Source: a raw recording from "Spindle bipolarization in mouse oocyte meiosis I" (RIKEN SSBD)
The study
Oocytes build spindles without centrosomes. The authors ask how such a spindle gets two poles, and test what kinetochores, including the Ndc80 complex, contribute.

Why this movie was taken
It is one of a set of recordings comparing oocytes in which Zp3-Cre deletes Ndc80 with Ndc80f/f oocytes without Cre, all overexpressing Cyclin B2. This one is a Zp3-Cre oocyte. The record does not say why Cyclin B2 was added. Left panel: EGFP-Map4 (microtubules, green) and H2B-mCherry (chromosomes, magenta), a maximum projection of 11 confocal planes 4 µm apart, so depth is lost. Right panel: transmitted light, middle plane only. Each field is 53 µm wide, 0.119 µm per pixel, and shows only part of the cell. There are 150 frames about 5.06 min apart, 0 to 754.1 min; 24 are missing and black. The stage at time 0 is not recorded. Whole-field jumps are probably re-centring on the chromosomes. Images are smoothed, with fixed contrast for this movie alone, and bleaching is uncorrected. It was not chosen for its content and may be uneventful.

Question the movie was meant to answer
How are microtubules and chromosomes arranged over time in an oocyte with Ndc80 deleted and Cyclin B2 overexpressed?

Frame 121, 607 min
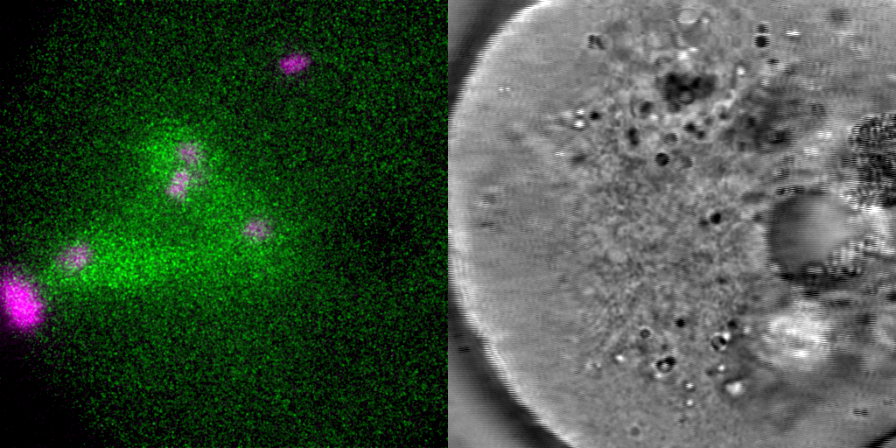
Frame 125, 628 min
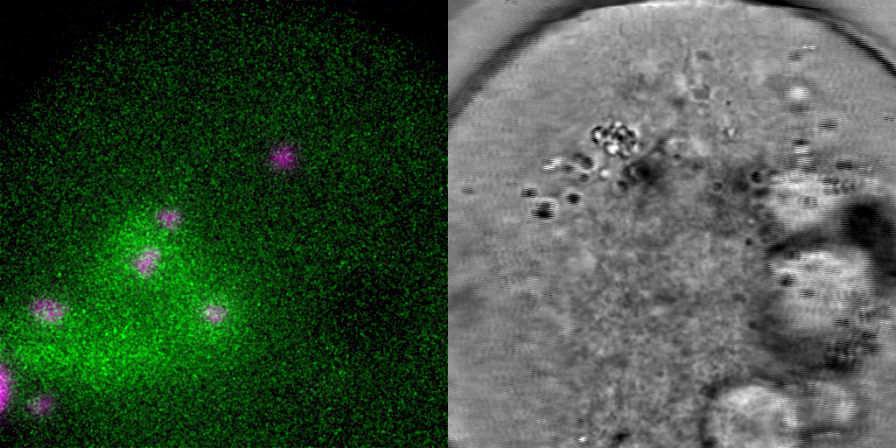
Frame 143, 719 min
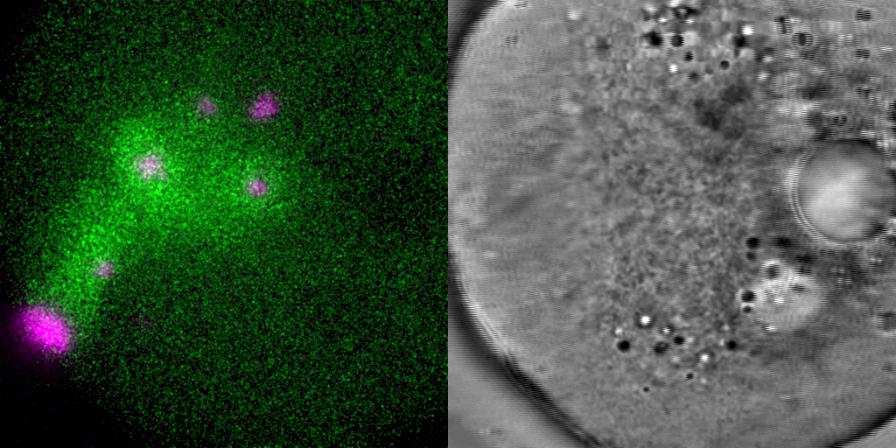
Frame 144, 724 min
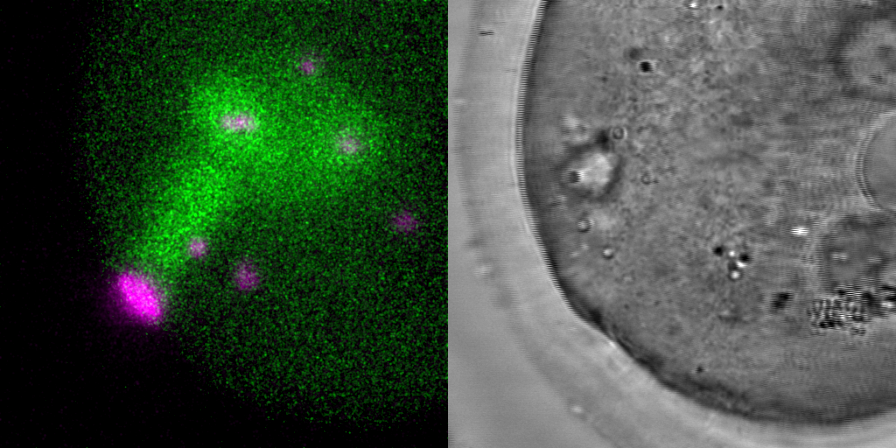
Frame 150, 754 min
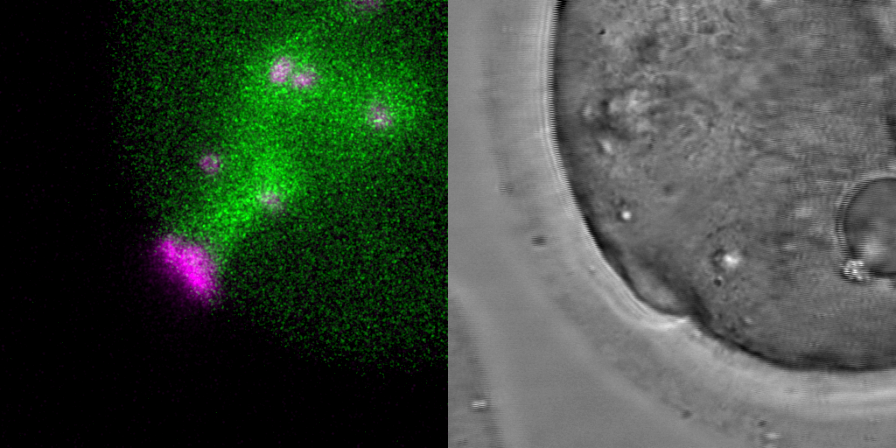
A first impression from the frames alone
Cortical chromatin mass ends up at or in a lens-shaped surface body, without any plate, anaphase or coordinated segregation. Seen: a very bright H2B mass lies at the cell margin from about 602 min. The EGFP-Map4 bundle ends against it by 719-724 min. A surface notch appears near 734 min, and by 749-754 min the mass is flattened along the edge. It lies at the outer limit of the cytoplasmic Map4 signal and coincides with a thin lens-shaped body. The other chromosomes stay compact. Established: chromatin near the mouse oocyte cortex can induce an actomyosin cap and bulge without a spindle. Inference: the oocyte may be isolating clumped chromosomes in a bulge or polar-body-like compartment while still arrested, with the bundle pushing or anchoring the mass. This would uncouple protrusion from chromosome segregation and anaphase. No extrusion was seen and transmitted light is a single plane, so a shallow bulge or fold is also possible.

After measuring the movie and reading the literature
Chromosome clump beside a late notch in egg surface
In one mouse egg cell lacking a chromosome-attachment protein, a clump of many chromosomes sits at the cell edge at the end of a microtubule bundle, and in the last half hour a small one-sided notch lies beside it; it may be the start of a badly divided polar body, but the movie ends too early to tell.

Whether this is a division cannot be tested here: there is no membrane, actin or securin marker, no second deleted oocyte, and no later footage. This report concerns one event in one cell.

Mouse oocytes normally hold their chromosomes on a two-poled spindle, move it to the cortex and, at anaphase, cut half of them off in a polar body. In this Ndc80-deleted, Cyclin B2-overexpressing oocyte the chromosomes lie scattered around an irregular microtubule mass. Late in the movie a large chromatin clump is at the cell margin, at the outer end of a microtubule bundle. Its H2B signal suggests roughly ten chromosomes, an underestimate because pixels are clipped. When it arrived is unknown, because the field had moved away; a similar clump was already peripheral at 96-192 min.

From 724 min the surface beside the clump is notched. In 6 of 6 measurable frames the deepest dip of the visible edge is within 9 um of the clump, on the same side, 1.0 to 1.65 um deep. The other flank reaches at most 0.57 um. More distant cortex reaches 0.8-0.95 um in three late frames, so the notch stands out by less than twofold, and its deepening is not significant. In the last two frames a dark line undercuts the bulge and outlines a lens. Lens and clump overlap only partly in a projection that loses depth, and Map4 is not excluded there, so a closed compartment is not shown. The one control oocyte keeps a metaphase-like spindle and shows no notch.

I favour, at about 0.42, the start of an abnormal first polar body. The source paper reports that Ndc80-deleted oocytes have checkpoint defects, degrade securin and enter aberrant anaphase I, with nondisjunction, so meiotic exit would be expected, though those cells lacked extra Cyclin B2. A one-sided furrow beside a cap is known for the second polar body. In meiosis I sustained protrusion needs a spindle and falling Cdk1 activity, but not chromosome separation.

Against this, the Map4 mass did not clearly shrink, chromosomes stay compact, and the control looks arrested. The first reader's alternative, a bulge in a still-arrested cell, and a passive dent both remain open. Absence of anaphase is not established either, given 4 um sampling, projection and missing frames.

The nearest opened paper already shows unsegregated chromosomes extruded in a protrusion, in meiosis II. What is left as new is a single candidate example, worth checking in the authors' longer recordings.

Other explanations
(1) Arrested oocyte, chromatin-induced actomyosin cap giving a shallow bulge (the reader's reading). FOR: no anaphase seen, control metaphase-like, chromatin polarises cortex without a spindle. AGAINST: in nocodazole-treated MI oocytes chromosomes alone gave no sustained protrusion, only small receding ones in 3 of 16; microtubules are present here, so it is not excluded. UNTESTED: no actin marker. About 0.27. 
(2) Mechanical dent or transient fold at the soft cortex. FOR: small, one-sided, about 30 min seen, depth lower in the last frame, other dips reach 0.8-0.95 um in late frames. AGAINST: deepest next to the mass in 6 of 6 frames. About 0.22. 
(3) Focus or registration effect, or a pre-existing body. FOR: single transmitted-light plane, jump at 143-144, deepest value of one measure in the sharpest frame. AGAINST: the lens becomes visible after the jump with the edge still resolved. About 0.09.

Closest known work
Nearest: PMC7162913 (opened, passages): low-dose nocodazole, MII mouse oocytes; the unsegregated chromosome set is enclosed in a protrusion and extruded, with an anillin ring at its neck. Same: unsegregated chromatin at a bulge. Differs: MII, activated, whole set, drug, extrusion completed. 
PMC6168559 (opened, passages): Cdk1 inhibition with stable securin in MI gives spindle-driven protrusion without segregation; chromosomes alone cause no sustained protrusion. Differs: drug-induced, Ndc80 intact. 
PMC3179692 (opened, passages): chromatin-induced cap protrusion independent of the spindle; midzone-induced furrow initially unilateral. Differs: activated MII eggs, DNA beads. 
PMC7253481 (source paper, opened, passages): aberrant anaphase I and nondisjunction in Ndc80-deleted oocytes without Cyclin B2. 
PMC7571700 (abstract opening only): C. elegans klp-18; bipolarity and segregation not required for the ring and chromosome extrusion. 
PMC5342138 (abstract opening only): Spc24 depletion in mouse oocytes; Mad2 loss, accelerated meiosis I, aneuploidy. 
LEFT AS NEW: only a single candidate example in an Ndc80-deleted, Cyclin B2-overexpressing MI oocyte, with no outcome.

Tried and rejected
Sealed compartment shown by a Map4 limit: rejected. Notch at an arbitrary place on the edge: rejected for position (6 of 6 frames beside the mass), but the depth margin is modest in late frames. Progressive ingression: not established (p=0.07). Splitting of the mass: none detected. Shrinking Map4 mass: not found. Circle fits for frames 119-142 were unreliable where mass or edge was cropped and are not used. Edge tracing near bright granules gave outliers; control outliers were inspected and were tracing failures. Could the processing have made it? The 4 um projection, smoothing and clipping can hide small segregation and make the mass look nearer the edge or overlap the lens when it lies at another depth. They cannot create the notch, which is in unprojected transmitted light, but its single plane can hide or exaggerate it. Missing frames and re-centring hide onset and arrival. Eight searches found no report of this event in Ndc80-deleted, Cyclin B2-overexpressing oocytes.

